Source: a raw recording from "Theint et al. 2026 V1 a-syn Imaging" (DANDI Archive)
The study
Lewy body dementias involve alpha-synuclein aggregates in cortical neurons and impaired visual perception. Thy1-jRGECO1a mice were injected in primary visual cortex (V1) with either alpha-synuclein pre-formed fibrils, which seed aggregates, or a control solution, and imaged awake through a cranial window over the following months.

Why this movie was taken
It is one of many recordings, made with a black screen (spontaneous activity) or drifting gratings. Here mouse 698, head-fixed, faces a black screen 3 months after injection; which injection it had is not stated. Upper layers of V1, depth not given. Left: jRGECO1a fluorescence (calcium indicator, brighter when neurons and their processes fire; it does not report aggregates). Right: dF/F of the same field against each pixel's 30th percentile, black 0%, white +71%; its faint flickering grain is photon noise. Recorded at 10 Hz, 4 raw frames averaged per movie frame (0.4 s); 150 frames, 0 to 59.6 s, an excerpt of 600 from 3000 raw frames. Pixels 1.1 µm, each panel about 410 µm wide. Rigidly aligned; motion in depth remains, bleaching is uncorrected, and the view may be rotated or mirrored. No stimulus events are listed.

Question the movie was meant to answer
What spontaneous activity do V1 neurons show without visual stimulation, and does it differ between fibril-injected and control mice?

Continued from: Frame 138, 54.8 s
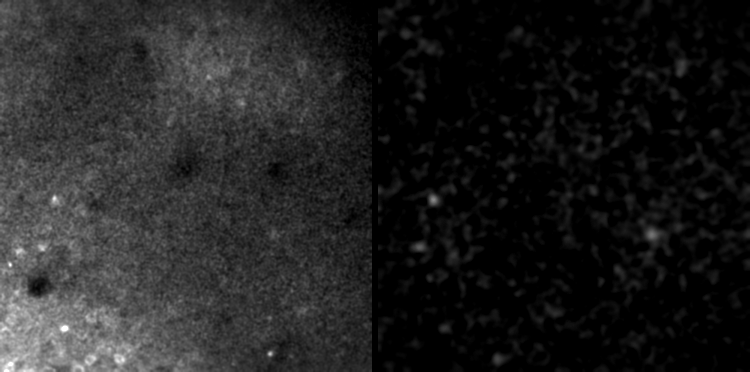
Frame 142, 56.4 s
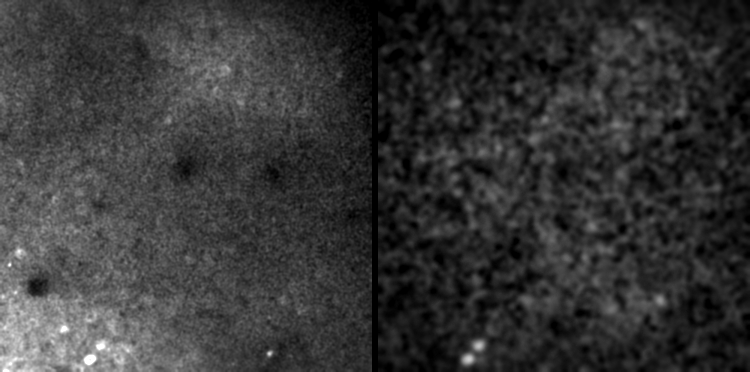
The network reaches a low at 55.2 s and rebounds, and during the rise one crowded-corner neuron gives strong evidence of firing. That cell is a dim ring from 54.8 to 55.6 s, a brighter ring at 56.0 s and an intensely filled body at 56.4 s. It was already in view, so calcium influx during a burst explains its brightening better than arrival from another depth; it is also the edge cell that fired at 52.0 to 52.4 s, so it fires in bouts. Its neighbour is newly bright at 56.4 s, and shared local input could recruit both.

A nearby ringed cell, probably the one that burst around 54.0 s, still shows weak dF/F at 55.2 s, supporting real clearance there. One mid-field neuron holds its signal through the low, then is lost at 55.6 s.

Neuropil recovers first on the far side, then almost everywhere, perhaps as synaptic drive returns unevenly. A soma bordering the crowded corner is strong only at 56.0 s, having been faint at 55.6 s, which fits a short burst seen with this fast indicator. Deposits and rings hold their places throughout.

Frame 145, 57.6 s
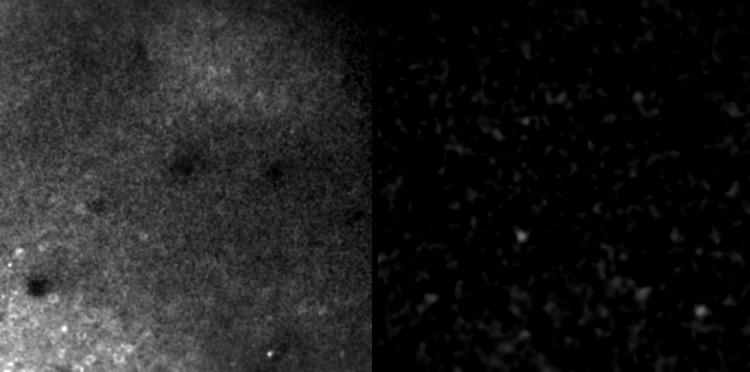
The network falls from its brief rebound into another trough, and one mid-field neuron outlasts the drop. That cell is weak at 56.8 s, strong at 57.2 s and still raised at 57.6 s as neuropil sinks below baseline almost everywhere, so it probably fired.

The crowded-corner neuron that was intensely filled at 56.4 s is a dim-centred ring with little dF/F by 56.8 s, at exactly the same place. Most of its signal is lost in one frame, within the range reported for Thy1-jRGECO1a once spiking ends, and the ring itself shows that the cell stayed in plane. The loss therefore supports a burst that stopped.

At 57.2 s several separate somata are raised, including one beside the vessel-like gap, and most are lost by 57.6 s, again as brief bursts would be. Meanwhile a ringed pair, probably the one noted earlier, can be made out with only one member raised, and another ring shows beside the gap; these are resting cells seen more easily against dimmer neuropil. Withdrawal of shared synaptic drive could lower the neuropil, and the fixed structures give no sign of a depth shift.

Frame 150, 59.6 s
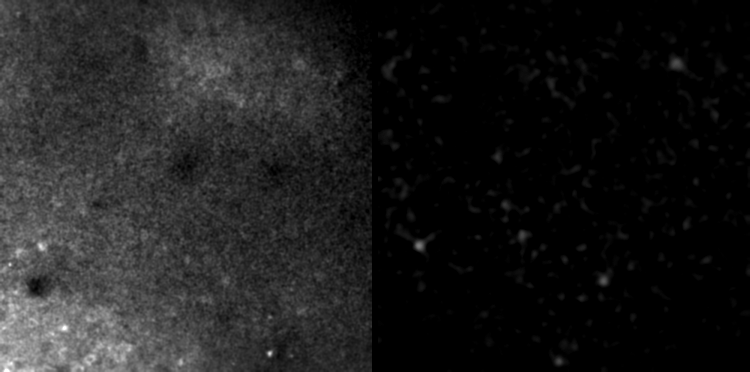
The network sinks to one of its emptiest states and rebounds, and the recording ends with neurons firing as the neuropil falls again. At 58.0 s dF/F is almost absent everywhere, including in the mid-field neuron that outlasted the previous drop, while vessel shadows and crowded-corner rings persist. Neuropil lies 12-15% below usual in every region, but the compact deposit keeps its brightness and fixed structures do not move, so lost synaptic drive is a better explanation than an excitation dip or a depth shift.

Neuropil recovers to 59.2 s, when it is raised more away from the crowded corner than near it. A far soma and a mid-field soma peak then and keep weaker signals at 59.6 s, as clearing calcium should; an edge cell shows only at 58.8 s, perhaps a short burst. A neuron near the vessel-like gap, faintly visible at 59.2 s, brightens at 59.6 s with short processes, probably dendrites, as neuropil falls. A burst is likely, since this cell has fired here before, though no decay follows to test it.

The excerpt supports sparse, shifting activity, but without a control or known injection it cannot show a fibril effect.

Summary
Pyramidal neurons in V1 fire in bursts even without patterned input, driven by recurrent, thalamic and arousal-related activity. Spikes admit calcium, which brightens jRGECO1a. Here small, changing sets of neurons took turns: three far spots at 0.0 s, gap-side cells from 1.2 to 2.4 s, and a neuron with repeated bouts before 9.2 s, from 12.4 to 14.0 s and again around 22 and 24 s. Busier spells came at 6.0 to 7.6 s, 28.0 to 30.4 s and 40.0 s, each with about ten or more cells at their height. Neuropil repeatedly sank and rebounded, with the deepest troughs at 9.2, 22.8, 32.4, 45.6 and 58.0 s, each about 14% below usual across the whole field, and its highest peak at 52.8 s. A compact deposit kept its brightness as neuropil varied, and fixed structures held their pattern, so weaker excitation or large depth shifts do not explain these swings; changing shared synaptic and axonal drive probably does. The tissue moved briefly at about 5.2 and 54.4 s, and slightly at 28 to 29.6 s. Firing is best shown where signals rose or fell in steps, as in the far soma at 11.6 to 12.4 s, the neuron beyond the gap at 26.0 to 27.2 s and the mid-field neuron at 53.2 to 54.8 s.

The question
The movie answers the first half partly and the second not at all. Spontaneous activity is sparse and shifts among neurons, usually a few at a time, with occasional wider co-activation and no travelling wave. Many cells lose their signal within one 0.4 s frame, which fits the 110-180 ms half-decay reported for Thy1-jRGECO1a lines (PMC6181368) and does not require them to leave the plane. Several keep a visible resting ring after a burst, as at 36.8 and 56.8 s. Small movements and the 0.4 s frames still limit estimates of rate and synchrony. Neuropil swings of similar size occur in another recording of this mouse and in one from another mouse of unknown injection. With one mouse here, unknown injection, no control and no aggregate marker, the movie cannot show whether fibrils change activity.

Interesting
Neuropil and somata are only partly coupled. Frames with brighter neuropil tend to hold more active cells, but neuropil also rises with few of them (11.2, 52.4 s), and some neurons stay bright as it sinks (38.0, 42.0 s). In awake mouse V1, neuropil patches are known to be far more correlated with each other than cells are (PMC5519560). Dendritic input and distant axons may follow a wider drive than local spiking. Confidence is moderate for the pattern, low for its source; pupil and running records, with a structural reference channel, would test it.

Close neighbours overlap only partly: one far pair fires in turn at 20.0 and 21.6 s, overlaps weakly at 24.0 s and alternates again at 33.2 and 34.8 s. They may share some inputs but not all. Confidence is moderate for asynchrony, low for its cause; pairwise correlations over the full recording, then paired recordings, could test this.

Compact bright dots, one far from the crowded corner and one within it, remain from 0.0 to 59.6 s with little dF/F. They are possibly lysosomal indicator, and their constancy suggests any depth shifts are small. Confidence is moderate that they are not firing, low about identity; LAMP1 and phosphorylated alpha-synuclein staining of the same field could distinguish lysosomes from aggregates.

